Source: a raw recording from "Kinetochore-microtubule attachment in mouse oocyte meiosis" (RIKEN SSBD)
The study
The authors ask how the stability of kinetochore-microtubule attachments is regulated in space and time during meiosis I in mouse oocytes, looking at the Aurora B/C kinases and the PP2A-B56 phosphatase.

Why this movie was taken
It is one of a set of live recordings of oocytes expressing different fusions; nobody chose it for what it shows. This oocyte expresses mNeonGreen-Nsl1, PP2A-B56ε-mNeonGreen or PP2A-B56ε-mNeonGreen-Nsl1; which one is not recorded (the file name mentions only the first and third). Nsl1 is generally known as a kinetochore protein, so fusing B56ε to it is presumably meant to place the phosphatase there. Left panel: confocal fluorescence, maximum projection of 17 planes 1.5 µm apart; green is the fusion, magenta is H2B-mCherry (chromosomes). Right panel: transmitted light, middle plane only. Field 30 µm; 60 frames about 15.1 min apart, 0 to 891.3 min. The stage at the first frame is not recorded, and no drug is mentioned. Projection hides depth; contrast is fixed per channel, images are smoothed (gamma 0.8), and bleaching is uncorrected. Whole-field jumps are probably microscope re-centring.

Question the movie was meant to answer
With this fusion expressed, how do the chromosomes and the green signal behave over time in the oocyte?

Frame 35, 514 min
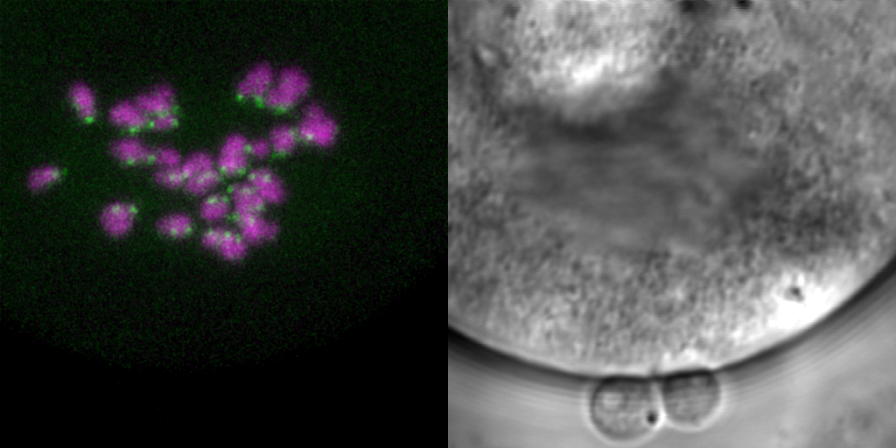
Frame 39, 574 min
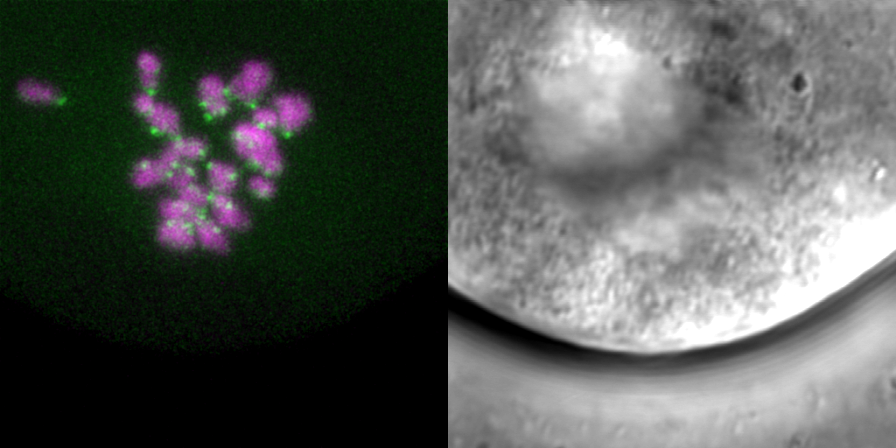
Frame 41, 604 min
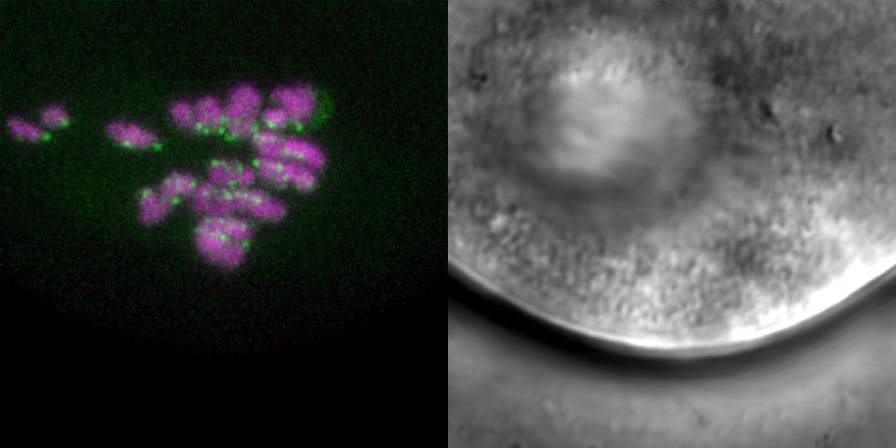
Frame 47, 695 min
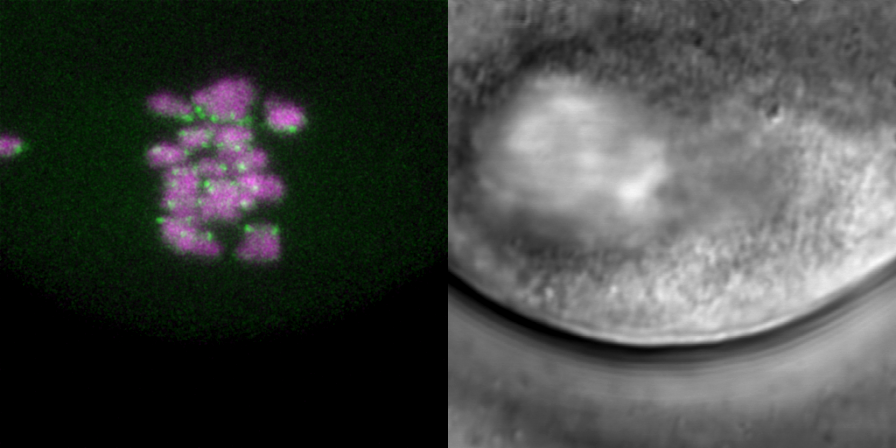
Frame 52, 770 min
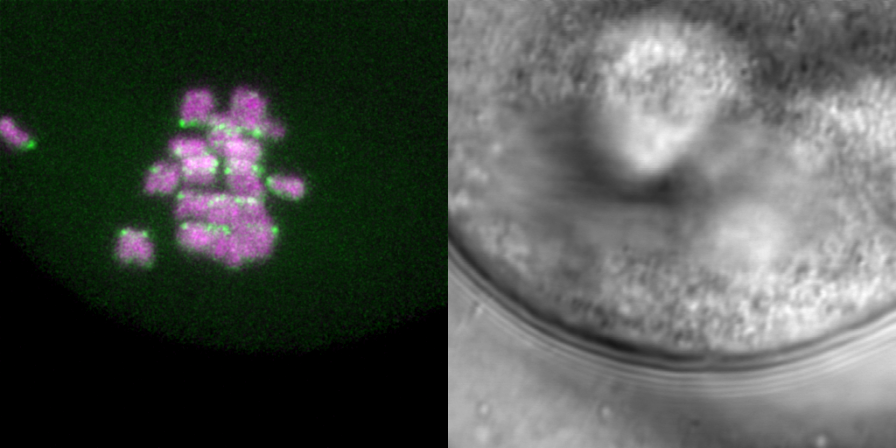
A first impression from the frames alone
The fusion spreads from kinetochores over whole chromosomes during a prolonged meiosis II. Seen: in meiosis I, signal on chromosomes is almost only in puncta. From about 514-574 min a haze appears along the arms, and by 695-786 min whole chromosomes are outlined, while H2B-mCherry changes little. Bleaching is uncorrected and should lower the signal, not raise it. Known: B56 binds partners that can occupy chromosome axes, including KIF4A, and shugoshin-PP2A protects pericentromeric cohesion. Inference: a new chromosomal binding site opens in meiosis II, or the fusion accumulates beyond its kinetochore sites. Arm phosphatase could alter cohesion, condensation or motor activity just as the chromosomes fail to stay aligned.

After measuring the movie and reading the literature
Tagged protein coats whole chromosomes in one egg
In one of four recorded mouse eggs, a tagged fusion of unrecorded identity sits almost only at kinetochores in the first meiotic division but coats whole chromosomes over about seven hours in the second; the other three eggs show only a weak haze.

What could not be tested comes first. Nobody recorded which fusion this egg expressed, no receptor was removed, no matched-expression control exists, and only maximum projections were available. The strong effect is in 1 of 4 eggs.

What is seen is clear. In meiosis I the green signal is paired puncta on nearly dark chromosomes. After polar body extrusion the chromosomes themselves turn green. Away from puncta and above local cytoplasm, signal goes from 17-42 units in MI to 73 at 514 min and 257-286 by 861-891 min, with little change in cytoplasm. More than 1 µm from any punctum it reaches about 200 on chromosomes and zero beside them, and stray single chromosomes are coated too. Blur, crowding and mCherry bleed-through do not explain that. Projection and a shallower spindle may inflate the size; red rises over the same frames, to about its MI level.

Other results weigh against a special MII event. The three other eggs also gain a weak haze in MII, from 1-3% to 5-12% of punctum brightness, a similar fold rise though far smaller in amount. A faint precursor exists in late MI. Polar-body chromosomes carry less coat at frames 30-33, but depth is unmatched, object ranges overlap in three of four frames, and the compact polar-body set had a haze in telophase.

The egg also shows a massive green structure between the separating chromosomes in anaphase I. It is absent in the two other eggs where both sets are visible; the third lost that frame, and all three show smaller green streaks later. Published work places PP2A-B56 with KIF4A at the central spindle, so I infer a B56ε fusion here and probably Nsl1 in the others. Construct and coat are confounded with one egg.

The observation stands; the interpretation is partly supported. The fusion does accumulate beyond its kinetochore sites. Whether a site opens in meiosis II, or an expressed protein slowly overflows, is not separated. KIF4A is a poor candidate for the coat from published mapping; Sgo2 and Repo-Man are untested candidates. An effect on alignment is untested: the coat precedes the scatter.

The record concerns meiosis I; the paper itself was not read. The nearest opened paper, a review of PP2A-B56 in mouse oocytes, describes kinetochore and centromere pools. A whole-chromosome signal in meiosis II, in one egg, is what remains as new. Labelled constructs at matched expression, imaged in full stacks through meiosis II, would decide.

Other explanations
1. Overflow of an expressed protein (about 30%). For: total chromosome-bound green rises; 3 of 3 other eggs gain a weak haze with a similar fold rise in arm/punctum; faint precursor in MI. Against: main-movie cytoplasm hardly rises, while in 2 of 3 others cytoplasm rises 10-fold or more from late MI without a strong coat; puncta also brighten late, so they are not plainly saturated. Unresolved.

2. Abnormal or deteriorating egg (about 10%). For: one egg, chromosomes scattered from about 770 min. Against: coat starts about 5 h earlier and chromosomes stay individual.

3. KIF4A on chromosome axes, the reader's example (about 5%). For: KIF4A lies on mitotic axes. Against: B56 and condensin binding judged mutually exclusive, no colocalisation with B56 on axes; mouse Kif4 in MII reported on spindle microtubules. Not tested here.

4. Artefact alone (about 5%). Maximum projection can add haze by stacking chromosomes and puncta, and a shallower plate brightens everything (red rises too). It may inflate the size and may explain much of the weak haze in the other three eggs and in the telophase mass. It should not give 188-203 units far from puncta against about zero beside them, nor coated stray single chromosomes. Raw stacks were not available.

5. The fusion is Nsl1 alone, with this egg an outlier: about 20% that the identity inference is wrong, cutting across the above.

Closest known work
Nearest opened: PMC7072534 (passages), a review of PP2A-B56 in mouse oocytes citing the source study. Same: organism, phosphatase, kinetochore and Sgo2 centromere pools. Left as new: a whole-chromosome signal growing in MII, in one egg.
PMC12357305 (passages): review; centromeric PP2A-B56 in MII.
PMC12436617 (passages): Sgo2 leaves pericentromeres at MI exit and returns in MII; similar timing, but not arms.
PMC8013787 (passages): Sgol2-PP2A at centromeres in MII.
PMC6398977 (passages): B56ε mainly centromeric in HeLa.
PMC4703885 (passages): Repo-Man recruits PP2A-B56 under Cdk1; mitotic cells, not oocytes.
PMC7108865 and PMC7041678 (passages): B56-KIF4A at the central spindle; axis KIF4A excludes B56.
PMC5268449 (passages): Kif4 in mouse oocytes, kinetochores in MI, spindle in MII.
PMC7787666 (not opened, abstract only): BUB-1 targets B56 to chromosomes in C. elegans oocytes.
A search on shugoshin at arms could not be run.

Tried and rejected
Rejected as sole causes of the main-movie coat: bleed-through, punctum blur, plate crowding, rise of cytoplasmic fusion. First arm-minus-surround curves gave a false peak in 150211 L5 (about 150 units, ring partly outside the egg); inside the cell and away from puncta it was 23-43. KIF4A as arm receptor: disfavoured from print only. 'Egg but not polar body' was dropped from the novel case: unmatched depth, overlapping object ranges in 3 of 4 frames, and a telophase haze on the polar-body set. Rim versus axis: unresolved. Coat as cause of misalignment: not testable; it precedes the late scatter, n=1. Shugoshin-arm search refused.

